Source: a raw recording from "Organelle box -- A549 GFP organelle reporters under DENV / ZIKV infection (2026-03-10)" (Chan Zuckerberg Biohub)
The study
Live human lung adenocarcinoma cells (A549), each well carrying one GFP-tagged organelle marker, were imaged in 3D every 6 h on a spinning-disk confocal under four conditions: two uninfected replicate wells, Dengue virus and Zika virus. The collection allows organelles and cell shape to be compared across conditions.

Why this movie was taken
It is one field of an uninfected control well (B2), one of 31 control fields with this marker (wells A2 and B2); there are 16 Dengue and 16 Zika fields. Nobody chose it for what it shows. Left panel: GFP-tagged H2BC21, a chromatin marker, in grey, as a maximum projection that may not span the cells' whole depth; gamma 0.7, and the brightest parts can saturate. Right panel: label-free phase of the same field, one plane, reconstructed from brightfield. Four frames, at 0, 6, 12 and 18 h after the first; 0.353 µm per pixel. Contrast is fixed across the movies; bleaching, drift and focus are not corrected. Cells can move, divide or detach unseen between frames. Fields of one well may overlap and are not independent replicates.

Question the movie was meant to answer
Without virus, what happens to the number, position, shape and chromatin appearance of the nuclei, and to the cells in phase, over 18 h?

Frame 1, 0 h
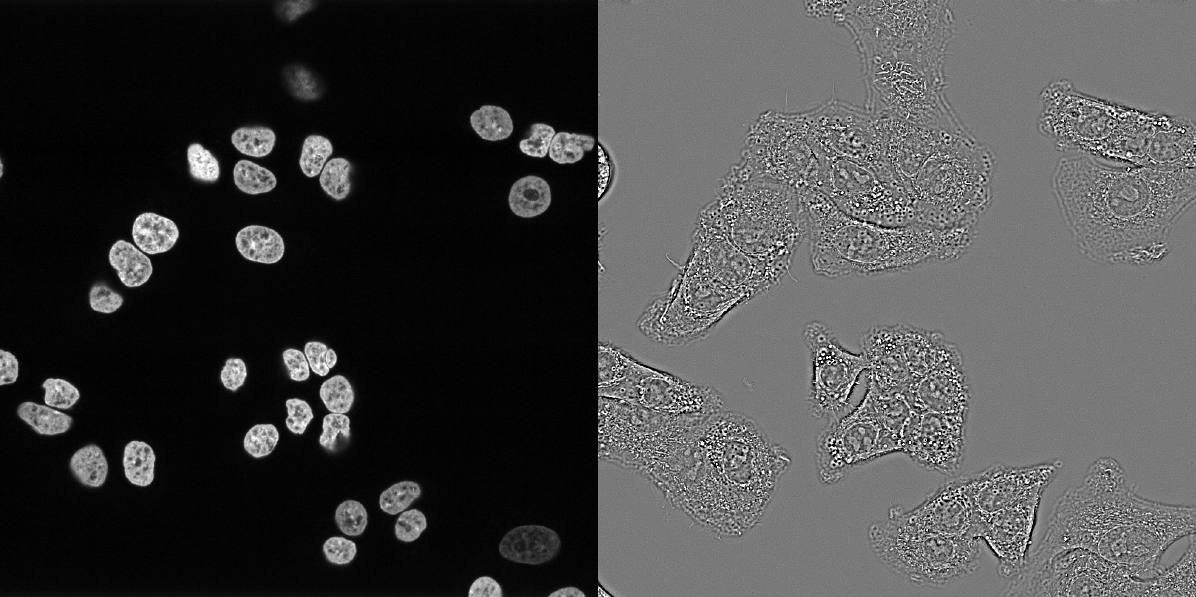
These are A549 cells, a lung adenocarcinoma line that grows as adherent epithelial islands and, in other work, doubles in roughly a day. GFP-H2BC21 is a core histone built into nucleosomes, so its signal reports where DNA lies and how densely it is packed; phase shows the cell bodies. With no virus present, this field is a baseline for proliferation, migration and nuclear form. At 6 h spacing, a mitosis of about an hour can easily fall between frames.

The cells start as spread, sparse islands with open substrate around them, so they have room to move and divide. Thin lamellae fringe many islands, and granular cytoplasm surrounds the nuclei. Roughly 35 nuclei are visible, counting those cut by the edges, and essentially all look interphase: chromatin forms a fine mesh with a brighter rim, probably heterochromatin at the lamina, and excludes dark holes, the larger ones probably nucleoli. No clear metaphase plate or separating anaphase set is visible.

The population is already uneven. Several nuclei are indented or lobed, one is compact and bright, and one is large and dim, perhaps from different H2B expression, ploidy, flattening or depth. A rounded cell cut by the left edge could be mitotic or detaching.

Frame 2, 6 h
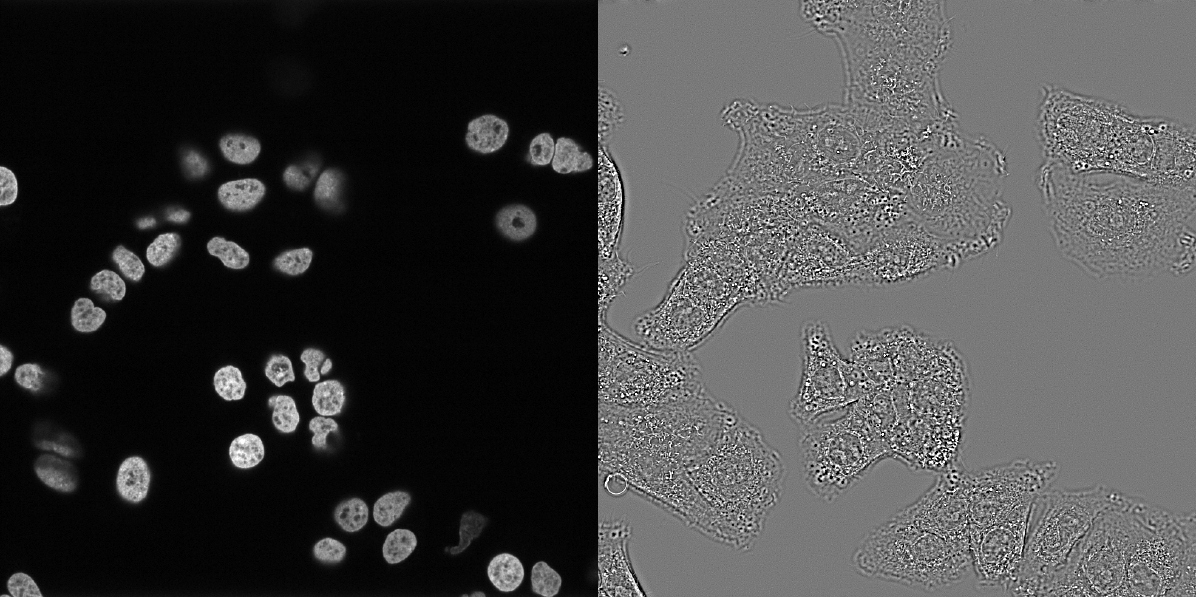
The islands are growing and closing up, as expected for healthy A549 cells; cell cover rises from about 44% to 52% of the field. Mitoses probably completed unseen. In the large upper island, the single nucleus near the lower margin (about 190 µm²) is replaced by two of 100-120 µm² whose summed GFP nearly matches it. Along the tapering arm, four in-focus nuclei now stand where there were three, and the two large ones there have given way to nuclei of about 100 µm² with roughly half the GFP each. Reduced size and halved histone signal fit early G1 daughters better than neighbours moving in. Two small blurred bodies beside the arm are dimmer than interphase nuclei and joined by a faint bridge, so they are more likely the ends of one bent nucleus, perhaps another daughter, than a telophase pair. The field total rises to about 40, partly through exchange at the edges.

Lamellae have spread into gaps within and between islands, and the two lower groups now touch. The rounded cell at the left edge has lengthened and shows an interphase nucleus, so it has not been lost. In the compact central island, lobed nuclei persist, one still beside a small chromatin body (a lobe or micronucleus), so these are lasting features. The large dim nucleus may now be the tailed one nearby, perhaps squeezed by neighbours. Several dimmer, blurred nuclei probably lie outside the sampled depth; their fading is not evidence of chromatin loss.

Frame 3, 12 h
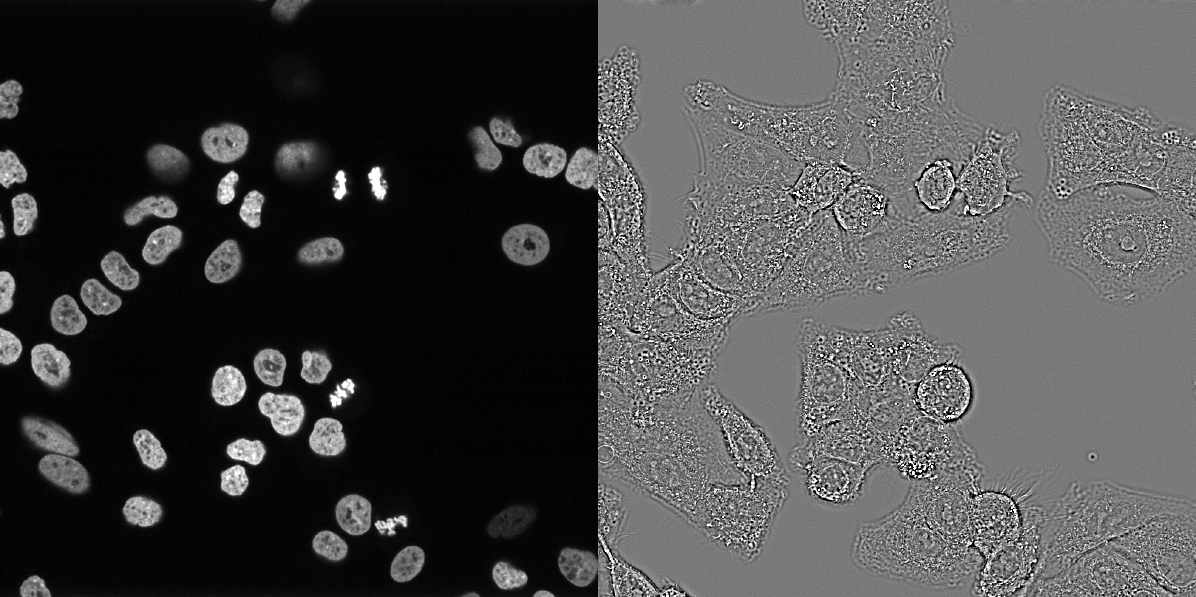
The culture is now caught dividing. In the upper island, one cell is in late anaphase or telophase: two compact chromatin masses have separated by about 13 µm, with two phase-bright bodies around them. Two other cells, in the central and lower islands, have rounded up around condensed, ragged chromosome masses, probably in prometaphase or metaphase. Hair-like retraction fibres tether the lower one to the substrate; in other cells such fibres keep small integrin adhesions after most focal adhesions disassemble at mitotic entry (PMC9106588).

Four other mitoses probably finished unseen, as single interphase nuclei have been replaced by pairs of smaller ones: in the upper island, at the central island's lower edge, in the lower-left group and at the near end of the right-hand island. The upper pair's cells are still rounded, so that division was recent. The arm's in-focus daughters have grown from about 100 to 135 µm² with a smaller gain in GFP, fitting G1 growth after the division inferred earlier, and a bent nucleus beside them is now sharply sampled. The total is nearly 50, partly because several nuclei have entered at the left edge, and the arm has met the left island; cells now cover about 60% of the field.

The dim lower-left nuclei have sharpened, supporting the depth explanation. The small chromatin body in the central island persists: it now overlaps the rim of its lobed nucleus as a brighter oval patch.

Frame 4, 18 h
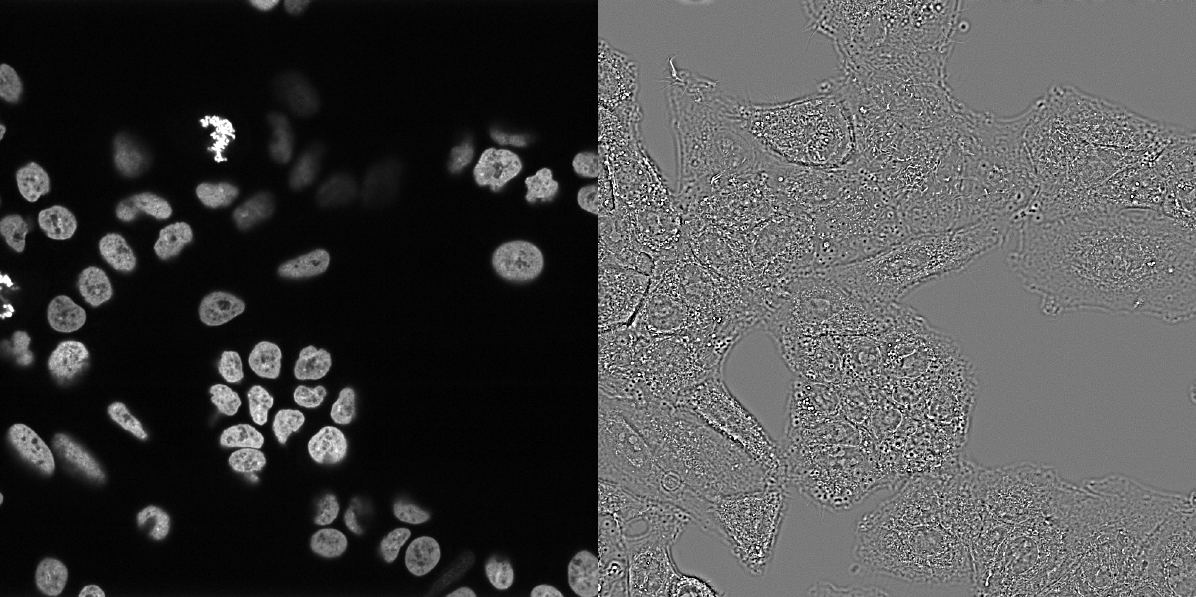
The control culture keeps proliferating, and the mitoses caught at 12 h have finished. The central island rises from seven interphase nuclei and one mitotic cell to eleven nuclei. That fits the mitotic cell plus two unseen divisions: the round nucleus and the large lobed nucleus are each replaced by a smaller pair whose summed GFP is within about 10% of the parent's. In the lower island, interphase nuclei replace the condensed chromosomes and the cell has respread, its retraction fibres gone; a second large nucleus there is also replaced by two smaller, partly blurred ones, probably another division. The telophase pair is probably now two faint, blurred nuclei in flattened cells, dim through depth rather than chromatin loss. Beside them, two blurred nuclei stand where one did, so a further unseen division is likely but less certain.

New mitoses have begun. One large upper-island nucleus is now a bright, ragged chromosome mass, probably in prometaphase; condensed chromatin at the left edge is too cut off to stage. The total is about 60, partly through edge exchange.

The upper island has joined the right and central groups, leaving a pocket of bare substrate beside the central island; cells cover about 70% of the field. The large lobed nucleus's likely division qualifies my "lasting features" note: lobing persists in some cells but need not block mitosis.

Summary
Uninfected A549 cells cycle through growth, mitosis and respreading. Interphase chromatin fills a nucleus in a flat cell; at mitosis the chromatin condenses and the cell rounds up, then the daughters decondense smaller nuclei and reattach. New cells and spreading lamellae together close the gaps between islands.

At 0 h, about 35 nuclei, essentially all interphase, lay in sparse islands. By 6 h smaller nuclei, with about half the GFP each, had replaced single ones at the upper island's margin and along its arm, so divisions had probably finished unseen. At 12 h three cells were in mitosis: one separated pair in late anaphase or telophase, and two rounded cells with condensed chromosomes, one tethered by retraction fibres. Four other divisions had probably finished since 6 h, one of them in the right-hand island. At 18 h the three mitotic cells had left mitosis, up to four more unseen divisions had probably occurred, another upper-island cell had entered mitosis, and condensed chromatin appeared at the left edge.

The central island, least affected by edge exchange, held seven nuclei at 0 and 6 h, seven plus a mitotic cell at 12 h, and eleven at 18 h.

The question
The movie answers it partly. Nuclear number rises from about 35 to 40, 50 and 60 across the four frames; exchange at the edges, especially arrivals on the left, inflates or masks part of this, but mitoses (12 and 18 h) and the central island's rise show real proliferation. Nuclei shift modestly within merging islands. Most stay oval, some lobed or curved, and interphase chromatin keeps its mesh and dark holes; the strong change is mitotic condensation. In phase, cells spread, round up, respread and join, with no widespread detachment or death evident; cover rises from about 44% to 70% of the field. Two other control fields also gain cover, one in this well from about 42% to 61% and a sparser one in the other well from about 32% to 40%, so the direction is shared but the pace is not. Depth and focus limit brightness and size measurements, 6 h gaps leave most lineages inferred, and one field cannot represent the control wells.

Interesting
1. The upper-island mitotic cell at 18 h has a broader chromosome mass (about 80 µm², against 30-40 in the two rounded mitotic cells at 12 h) and a wider, less rounded outline. Its nucleus was already one of the largest at 12 h. It may be earlier in prometaphase, or carry more chromosomes. Its GFP is at least twice that of those two cells but close to the sum of the telophase pair, and rounded cells may lie partly outside the sampled depth, so extra DNA is not shown. Imaging every few minutes and measuring DNA content would separate these.

2. The broad cell of the right-hand island appears to keep one large nucleus in all four frames while neighbours multiply. It could be in a long cell cycle, polyploid or withdrawn from cycling. Its identity is fairly secure, but 18 h is shorter than a typical A549 cycle, so arrest is only a guess. Longer tracking with a FUCCI reporter, EdU and p21 staining would test it.

3. A small chromatin body accompanies one lobed central-island nucleus throughout: abutting it at 0 h, apart from it at 6 h, then overlapping its rim at 12 h and probably 18 h. It could be a persistent micronucleus sliding over the nucleus, or a lobe joined to it outside the sampled depth. Its persistence is fairly clear, its nature uncertain. Full z-stacks at short intervals with a lamin marker would show whether it is separate.

